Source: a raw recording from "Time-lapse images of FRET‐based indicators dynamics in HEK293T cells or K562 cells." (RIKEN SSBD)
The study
Clustered protocadherins are cell-surface adhesion proteins involved in neuronal self-recognition. Two separately transfected live human HEK293T populations were mixed and imaged 24 h later on an Olympus FV1000 confocal. One expresses mouse protocadherin γB2 with the FRET donor mTurquoise2 in ectodomain EC1, the other γB2 with the acceptor Venus in EC5. Both lack the intracellular domain and carry optimized linkers.

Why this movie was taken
It is one of a set of one-minute acceptor-photobleaching recordings comparing original with optimized linkers and matched with mismatched pairs. One 60x confocal plane at a donor-acceptor cell contact, 27.6 x 7.2 µm. Top, cyan: donor (405 nm excitation). Bottom, yellow: acceptor excited directly at 515 nm, not a FRET channel. 60 frames, about 1.04 s apart, 0 to 61.4 s. Between frame 10 (9.4 s) and frame 11 (10.5 s), a brief full-power 515 nm pulse was aimed at a 2.8 µm circle, not drawn, centred about 67% from the left and 44% from the top of each panel. Lightly smoothed, enlarged 3x (0.046 µm per pixel); fixed linear contrast per channel, no drift or fading correction. Temperature unknown; no EGTA.

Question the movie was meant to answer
Does donor intensity in the targeted spot change after the bleaching pulse, compared with the rest of the contact, and how do both channels behave afterwards?

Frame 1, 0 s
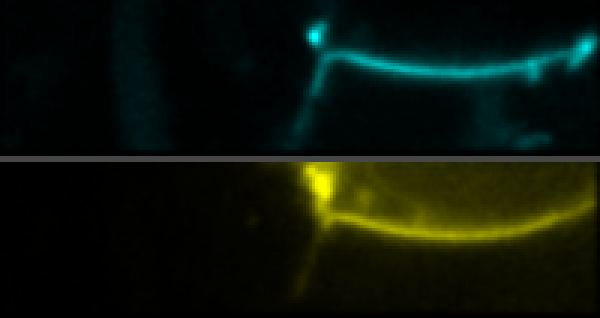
Two HEK293T cells, each making half of a FRET pair, are held together by protocadherin γB2. From structural work, γB2 molecules on facing membranes bind homophilically as antiparallel EC1-EC4 dimers, with EC1 of one lying against EC4 of the other. Donor mTurquoise2 in EC1 should therefore sit near acceptor Venus in EC5 only when the two proteins bind in trans. In other studies, cis pairing through the membrane-proximal domains links these dimers into zipper-like arrays, which would concentrate and probably restrain γB2 at contacts. Without its intracellular domain, γB2 should still adhere, but cannot signal through that domain.

Before the pulse, the contact is already established: both labels concentrate along the same curved interface. Diffuse Venus fills the cell above, marking it as the acceptor cell and probably including γB2 in internal membranes; weaker mTurquoise2 patches below fit intracellular γB2 in the donor cell. Both labels also accumulate at the left corner, perhaps as folded membrane or clustered protein, and continue weakly down a side branch.

Overlap alone cannot show nanometre proximity. If Venus is accepting donor energy, destroying it locally should brighten mTurquoise2 there but not elsewhere along the contact; later Venus return would report exchange of γB2.

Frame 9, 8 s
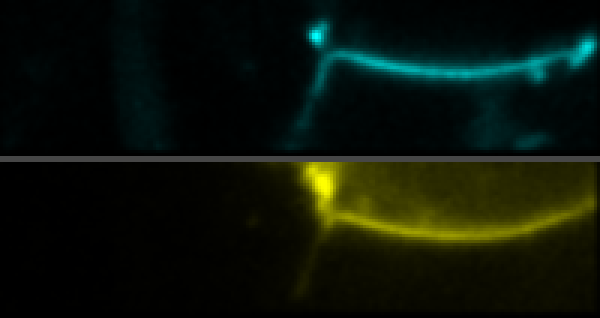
The adhesive contact holds steady over these 8 s, before the bleaching pulse. mTurquoise2 and Venus keep tracing the same curved interface, with its shape and the donor-rich clumps near its right end almost unchanged, and any fading is slight. This is the baseline for judging a donor rise after the pulse. It does not show that γB2 is immobile, because molecules could swap places within a uniformly labelled contact without altering its brightness.

Inside the acceptor cell, by contrast, membranes are moving. A soft Venus-rich spot near the corner of the contact blurs within a second or two, then weakens and lies slightly closer to the interface. This supports the earlier suggestion that some γB2 sits in internal membranes. The spot is probably a vesicle or a piece of a larger compartment shifting through or out of the focal plane. No fusion with the contact is visible, so delivery of γB2 to the surface cannot be inferred.

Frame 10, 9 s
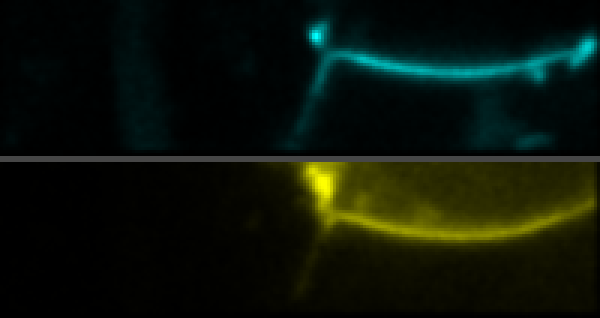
The contact is unchanged in this last frame before the pulse. mTurquoise2 and Venus still follow the same curved interface, with no local donor rise or acceptor loss around the site about to be targeted. Neither cell is visibly pulling away or sliding, so an abrupt, local change in the next frame could be credited to the pulse rather than to drift or remodelling of the adhesion. The donor is still in its starting state: if trans-bound γB2 brings Venus close enough, part of the mTurquoise2 emission is already being quenched, but a steady signal cannot show that.

Inside the acceptor cell, soft Venus-rich patches persist just behind the contact, and the one nearer its middle looks slightly clearer. That difference is close to frame-to-frame flicker. It fits internal membranes shifting through the focal plane, and gives no evidence of γB2 delivery to the contact.

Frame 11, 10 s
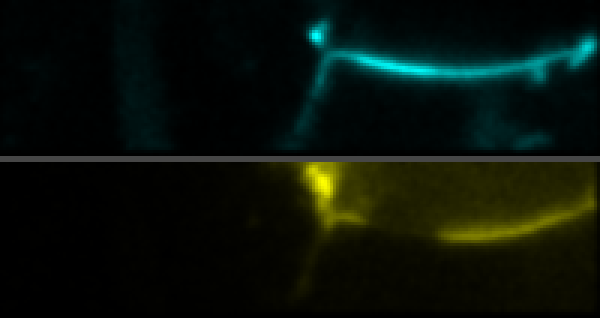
Destroying Venus in the targeted stretch has released mTurquoise2 from quenching, so trans-bound γB2 was bringing donor and acceptor within FRET range across the two membranes. In one frame interval Venus falls by about 90% along roughly 3.6 µm of contact, somewhat more than the 2.8 µm circle, and mTurquoise2 brightens by about 40% along the same stretch. Donors in the clumps and in the untargeted contact barely change, and the interface keeps its shape, so γB2 recruitment or membrane movement is unlikely. Photoconverted Venus could mimic a donor rise, but Venus just behind the contact loses half its signal with only a small donor-channel increase there; that weakens this alternative, though the internal pool is dimmer.

Both boundaries are still fairly sharp, so contact γB2 has mixed little in this first second. Venus flanking the gap loses about a tenth toward mid-contact and a quarter toward the corner, so some bleaching reached beyond the target. Venus inside the acceptor cell also dims beyond it, and the patch near mid-contact is gone. Probably the pulse bleached above and below the focal plane, because the faint Venus haze over the donor cell drops too; mobile internal Venus could have spread the loss further.

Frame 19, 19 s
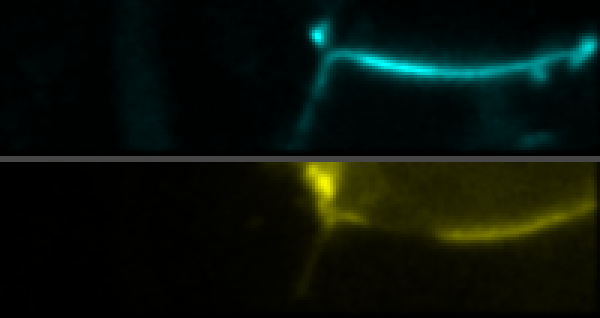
The γB2 at this contact is barely exchanging: nine seconds on, the bleached stretch remains almost empty of Venus, and its two edges have hardly moved inward or blurred. Trans binding alone need not hold a cadherin this still: LI-cadherin, trapped by trans bonds in HEK293 contacts, still diffuses at about 0.1 µm²/s (PMC3478510), which would have smeared such edges by a micrometre or so in this time. Trans bonds combined with cis links, which γB2 ectodomains form in solution (PMC5106212), are probably the restraint, since these constructs have no intracellular domain to anchor them. Bleaching above and below the focal plane would slow refilling from those directions, but would not keep the in-plane edges sharp.

mTurquoise2 stays bright along the same stretch, as expected while acceptor is missing. This does not show that the donor is immobile, because a fresh donor entering the gap would also be unquenched.

Inside the acceptor cell, by contrast, diffuse Venus just behind the gap has risen by about a fifth since the pulse, so the internal pool is mobile and refills within seconds. Internal membranes near the corner also keep shifting, yet neither visibly resupplies the gap.

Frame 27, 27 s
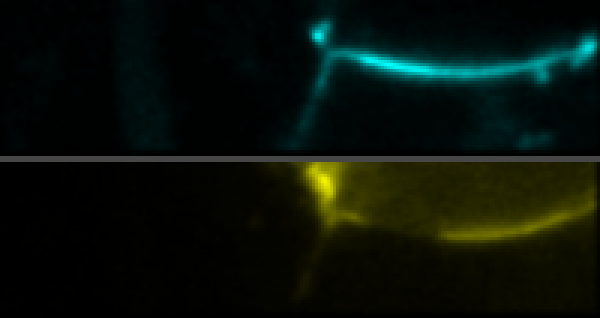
The γB2 at this contact stays locked in place. About 17 s after the pulse, the stretch that lost Venus is still nearly empty, and neither edge has moved inward or softened noticeably. Edges this sharp after this long suggest effective diffusion of about 0.01 µm²/s or less, which strengthens the earlier case for restraint. A sizeable pool of free, mobile γB2 should have begun to refill the gap with a dim haze. Its absence suggests that most acceptor γB2 here is held, probably in trans-bound arrays with slow turnover.

mTurquoise2 along this stretch is as bright as at 19 s and still far brighter than along the neighbouring contact, so its release from quenching persists without any sign of renewed FRET. Intact Venus beside the gap has meanwhile lost nearly a fifth of its signal since just after the pulse, and donors there have brightened by several per cent. Imaging bleaching of the acceptor is probably beginning to unquench the untargeted contact too.

In the donor cell, the faint mTurquoise2-labelled patches away from the contact change shape only slightly, within the flicker, and show no delivery to the surface.

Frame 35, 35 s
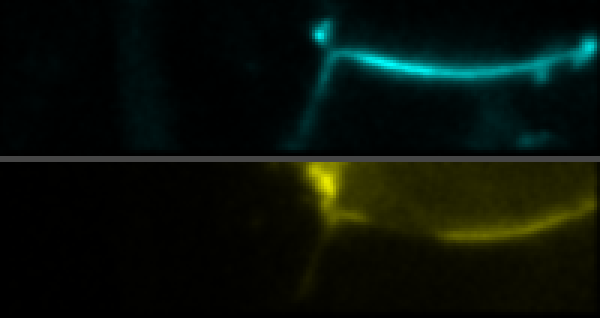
The γB2 at this contact still shows no measurable turnover 25 s after the pulse. The stretch without Venus remains nearly empty, and small differences at its edges are no larger than the flicker between frames.

mTurquoise2 is still brighter along that same stretch, and its step down to the neighbouring contact still lies where intact Venus begins. Bound pairs have therefore not slid along the interface as a group. The donor step alone cannot show that donors are fixed: any donor crossing the edge and re-pairing would take on the quenching state of its new partner. The stationary Venus edge is the better evidence for restraint, and it applies to the acceptor side.

Inside the acceptor cell, diffuse Venus shows no comparable sharp-edged hole behind the contact, fitting a more mobile internal pool. That pool still does not visibly resupply the gap, so delivery to this stretch is probably negligible over this time.

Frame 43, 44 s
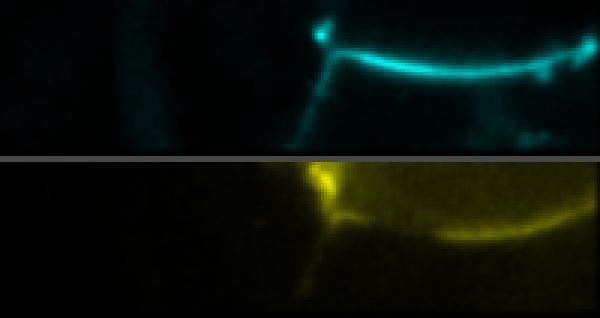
The acceptor γB2 at this contact remains held in place 34 s after the pulse. Venus has not visibly refilled the bleached stretch, and its boundary with intact Venus toward mid-contact keeps its position and abruptness. Blur below about half a micrometre over this time would put effective diffusion at a few thousandths of a µm²/s, several-fold tighter than the 27 s estimate. A long-lived, trans-bound array remains the likeliest explanation, although crowding in the contact could contribute.

mTurquoise2 is still brightest where Venus is missing, so donors there remain unquenched, but their lead over the neighbouring contact has begun to shrink. Two small changes account for this: donors in the gap have faded by a few per cent, while those beside it remain several per cent brighter than just after the pulse. Intact Venus beside the gap has lost about a quarter of its signal over the same time, so gradual unquenching by imaging bleaching is likely there, and a shrinking donor difference does not mean that FRET has returned.

In the donor cell, the faint internal mTurquoise2 patches only shift within the flicker, with no visible delivery to the contact.

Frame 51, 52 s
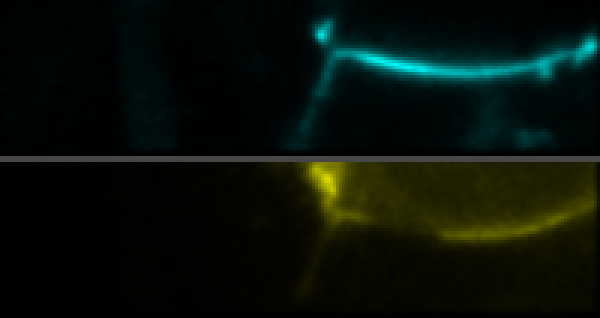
The γB2 contact still exchanges little acceptor 42 s after the pulse, and adhesion appears to have survived bleaching: mTurquoise2 runs unbroken through the stretch without Venus, with no sign of the membranes parting. Destroying the acceptor's fluorophore has apparently left its grip on the donor cell intact.

Two routes of replacement would look different. Slow diffusion would blur the Venus edges, whereas unbinding into a fast, free pool would brighten the whole gap evenly while its edges stayed put. The gap has not brightened, and any blurring is still marginal. This limits exchange across micrometres of contact, not the lifetime of one bond: γB2 trans dimers are fairly weak in solution (dissociation constant about 22 µM, PMC5106212), so single bonds could break and re-form within a crowded or cis-linked array that keeps each molecule in place. Light-induced crosslinking by the full-power pulse could also hold bleached molecules in place, and this movie cannot exclude it.

Donors remain brightest along the gap, so their release from quenching persists. The Venus-rich corner dims slightly further without spreading into the gap, which fits imaging bleaching better than export of γB2 along the contact.

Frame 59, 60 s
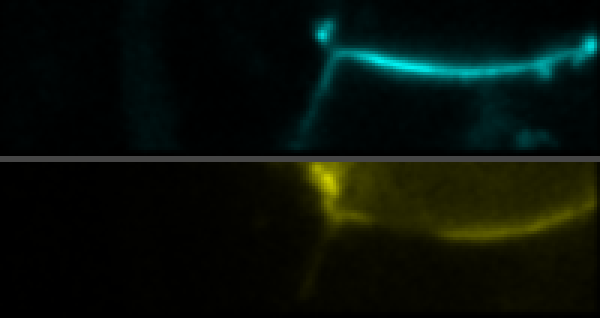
The γB2 contact ends the minute much as the pulse left it: 50 s on, acceptor γB2 has not visibly refilled the stretch without Venus, while mTurquoise2 there is still brighter than along the neighbouring contact. Donor release from quenching has therefore lasted, and trans-bound γB2 remains the best explanation for the FRET.

The Venus edge toward mid-contact has softened slightly in these last seconds, from a blur of about 0.6 µm to about 0.75 µm, without shifting its midpoint appreciably. Slow lateral exchange at a few thousandths of a µm²/s would produce this, but the Venus line has also broadened a little across its width, so a slight tilt or focus change of the contact could contribute. Either way, redistribution is far too slow to fill the gap within a minute.

Venus at the corner and untargeted contact is again slightly dimmer, fitting continued imaging bleaching. Faint internal Venus near the corner still shifts between frames without feeding the gap. Whether γB2 is reversibly restrained or permanently trapped would need longer recording, or calcium removal to undo adhesion.

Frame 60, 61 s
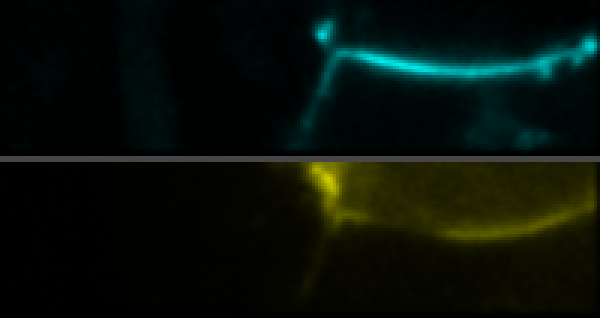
The γB2 contact does not change in this last second. Venus is still missing from the bleached stretch, mTurquoise2 is still brightest there, and small differences in the faint internal mTurquoise2 patches of the donor cell are flicker.

The minute therefore ends with a consistent picture. Donor and acceptor were made in separate cells, so a donor rise confined to the stretch that lost Venus, within one frame of the pulse, is best explained by FRET across the two membranes. Its persistence fits acceptor γB2 that hardly redistributes along the contact. How strongly the donors were quenched, and how far this depends on matched γB2 or the optimized linkers, needs intensity measurements and the comparison recordings.

Both Venus edges support restraint, in different ways. The one toward the corner is dimmer but still the sharper of the two, and it has moved about 0.25 µm together with the corner, so it travels with the membrane rather than dissolving. The one toward mid-contact has stayed almost in place and is only slightly softer than before.

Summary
Protocadherin γB2 from two HEK293T cells adheres in trans along a curved contact, bringing mTurquoise2 in one cell close to Venus in the other. From 0 to 9.4 s both labels follow the interface steadily, while faint Venus-labelled membranes shift inside the acceptor cell. At 10.5 s the pulse has destroyed about 90% of Venus along roughly 3.6 µm of contact, and mTurquoise2 along the same stretch is about 40% brighter, probably because donors in trans-bound pairs are no longer quenched.

From then to 61 s the gap stays unfilled and adhesion visibly persists, although diffuse Venus just behind it recovers partly within about 8 s. Acceptor γB2 therefore exchanges little along the contact, with effective diffusion of a few thousandths of a µm²/s or less, probably because trans bonds combined with cis links or crowding hold it; photocrosslinking is not excluded. In the last 10 s or so the edge toward mid-contact softens slightly, through slow exchange or a small tilt of the contact. Intact Venus fades gradually, fitting imaging bleaching. The corner and the nearer donor clump move 0.3 to 0.4 µm over the minute, in step with a faint donor-labelled band far from the contact, so most of that is a shared shift.

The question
Yes, donor intensity rises in the targeted spot. Between 9.4 and 10.5 s mTurquoise2 brightens by about 40% where Venus is lost, while the donor elsewhere along the contact changes by a few per cent at most. The gap persists to 61 s and the donor there stays bright, but its ratio to the neighbouring contact falls from about 1.65 to 1.47. Donors in the gap fade by only a few per cent, while those beside it brighten by about 9% as their Venus falls by a third, so gradual unquenching outside the gap explains most of the change, without renewed FRET. The movie answers the direction, place and persistence of the change clearly, but FRET efficiency only partly. Three companion recordings, measured the same way, rise by about 27% and 57% with optimized linkers and 12% with original linkers; the direction fits better linkers, but so few contacts cannot settle it, and unpaired controls are still needed.

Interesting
1. Donor-rich clumps near the contact's far end have no matching Venus clump. They could be folded or internalising donor membrane carrying unpaired γB2. The mismatch is clear, its cause uncertain. Test with a membrane dye, z-stacks and an endocytosis block.

2. The two Venus edges behave differently. The one toward the corner moves about 0.25 µm with the corner, while the one toward mid-contact stays within about 0.1 µm although structures on both sides of it shift. The contact may be deforming rather than moving as a rigid line. Confidence is low, because texture near mid-contact is weak and focus may change. Test by tracking in three dimensions, with and without actin inhibitors.

3. Acceptor γB2 stays restrained without its intracellular domain, whereas trans-bound LI-cadherin in HEK293 contacts moves at about 0.1 µm²/s (PMC3478510). This suggests that cis links or crowding add to trans binding. Slow redistribution is well supported; the mechanism is not. Compare recovery in unpaired membrane, in trans- and cis-interface mutants, after EGTA and at lower bleaching power. Bleaching mTurquoise2 would test donor mobility.

